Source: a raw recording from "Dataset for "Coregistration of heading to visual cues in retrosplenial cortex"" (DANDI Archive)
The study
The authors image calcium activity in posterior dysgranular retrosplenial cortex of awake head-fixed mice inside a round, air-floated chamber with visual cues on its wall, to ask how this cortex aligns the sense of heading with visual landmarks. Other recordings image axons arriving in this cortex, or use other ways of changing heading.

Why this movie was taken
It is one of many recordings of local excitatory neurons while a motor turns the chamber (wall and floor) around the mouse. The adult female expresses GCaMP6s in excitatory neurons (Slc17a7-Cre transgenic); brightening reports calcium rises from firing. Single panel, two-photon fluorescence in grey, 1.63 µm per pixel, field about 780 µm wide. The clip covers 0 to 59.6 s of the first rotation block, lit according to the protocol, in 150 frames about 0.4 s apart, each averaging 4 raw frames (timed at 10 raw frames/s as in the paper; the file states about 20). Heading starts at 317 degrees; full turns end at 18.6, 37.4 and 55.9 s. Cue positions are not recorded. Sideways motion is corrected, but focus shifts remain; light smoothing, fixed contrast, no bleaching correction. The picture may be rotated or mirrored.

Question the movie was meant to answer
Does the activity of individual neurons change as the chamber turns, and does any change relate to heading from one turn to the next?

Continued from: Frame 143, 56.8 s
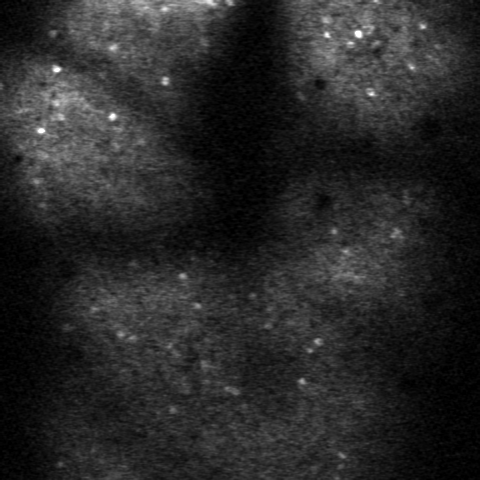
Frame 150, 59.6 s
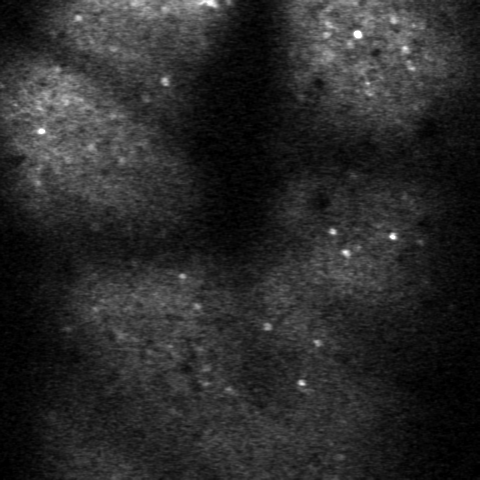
Neurons in the right-hand tissue probably fire early in the fourth turn, while two left-hand cells let their calcium fall. A neuron beside the lobed cluster brightens from 56.8 to 57.6 s and remains bright to the end. It is not the cell that strengthened over 38.4–39.6 s, which lies about 40 µm away and also flickers here; this one was fading then, and it was dark early in the second turn, so it shows no heading repeat.

The left patch's top and inner cells dim by 58.4 s and are almost lost in the neuropil by 59.6 s, while the outer cell stays saturated, briefly with a thin process, probably its dendrite, beside it at 57.2–57.6 s, as at 20.4 s.

From 58.4 to 59.2 s the lobed cluster again gives way to the compact cell, so the tissue has probably changed depth slightly. The lower-tissue cell appearing at 59.2 s could be firing or newly in focus.

Across three turns, some individual neurons probably change their firing, but it follows brain shifts and their aftermath more clearly than heading, and heading tuning remains unproven.

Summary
Retrosplenial excitatory neurons combine visual and head-direction input, and GCaMP6s turns their spike bursts into slowly fading calcium signals. Small, changing subsets were bright at any time. Some changes look like real bursts, because they were gradual and dark holes stayed put. Three left-hand neurons lit up by 6.4 s and declined until 13.6 s while neighbours peaked in turn; at 20.4–21.6 s cells passed activity along again; a deeper left-hand neuron climbed from about 29 to 30.4 s as its neighbours faded, and again from 45 to 47.6 s. Two right-hand neurons brightened separately, one at 38.4–39.6 s and the other at 56.8–57.6 s.

The main repeating event was movement of the tissue in depth. Near 5.2, 14.8, 25.2, 32.0, 36.4, 40.4, 47.4 and 53.4 s, and partly near 22.6 s, the usual cells and dark holes faded, largely the same alternative set of cells appeared, and the original view came back within about half a second to a second. After the eight full shifts cells and neuropil brightened together and faded over about 2 s; the partial shift gave a weaker rise. About half of 190 tracked spots rose reliably after returns, against about ten expected by chance. Movement or arousal may drive part of that rise, but depth change adds to it.

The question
Partly. Individual neurons probably do change their firing, most convincingly at 6.4–13.6 and 29–32 s. Heading tuning is not shown. With the shifts excluded, about 14 of 190 spots repeated their heading profile across three turns at the 5% level, where about ten are expected by chance, and the population was no more repeatable than when turns were misaligned. The best candidate is the deep left-hand neuron, which peaked at 13.6, 30–32 and 47.6 s, broadly in the same part of each turn; but it also brightened near 22.4, 36 and 43.6 s, its match was within chance, and in a second recording of this field it stayed bright almost throughout a full turn and more, though perhaps at another depth. The left-hand trio argues for another cause: it brightened after shifts at opposite headings, and its 35 s prediction failed. The two right-hand neurons are different cells, so they are not a repeat. More turns, depth correction and recorded cue positions are needed.

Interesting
1. The innermost cell of the left-hand trio was strongly bright after the four deepest shifts (5.2, 14.8, 25.2 and 53.4 s) and much weaker after the shallower ones, regardless of heading. It may respond to larger body movements, or those shifts may leave the tissue at a slightly different depth. It stays bright for seconds after the holes recover, which favours firing. Body video, a calcium-independent structural marker and volumetric imaging would test this.

2. The shifts themselves were scattered across headings, as were three in a second recording of the field, so the chamber's position does not seem to trigger them. The animal is not visible, so spontaneous posture change or stepping is only a guess.

3. One round upper-right neuron is near saturation for most of the clip, but dims by about half between 18.4 and 21.2 s while focus holds. High resting signal alone would not do that, so it probably fires almost continuously and pauses. Lower-gain imaging and targeted electrical recording would test this.

4. Two adjacent lower-tissue neurons brighten together after most shifts from 23 s on, but only one did so near 6.4 s and mainly one at 15.6 s. The second may have been recruited later, or a slow depth drift may have brought it into focus. Confidence is low.

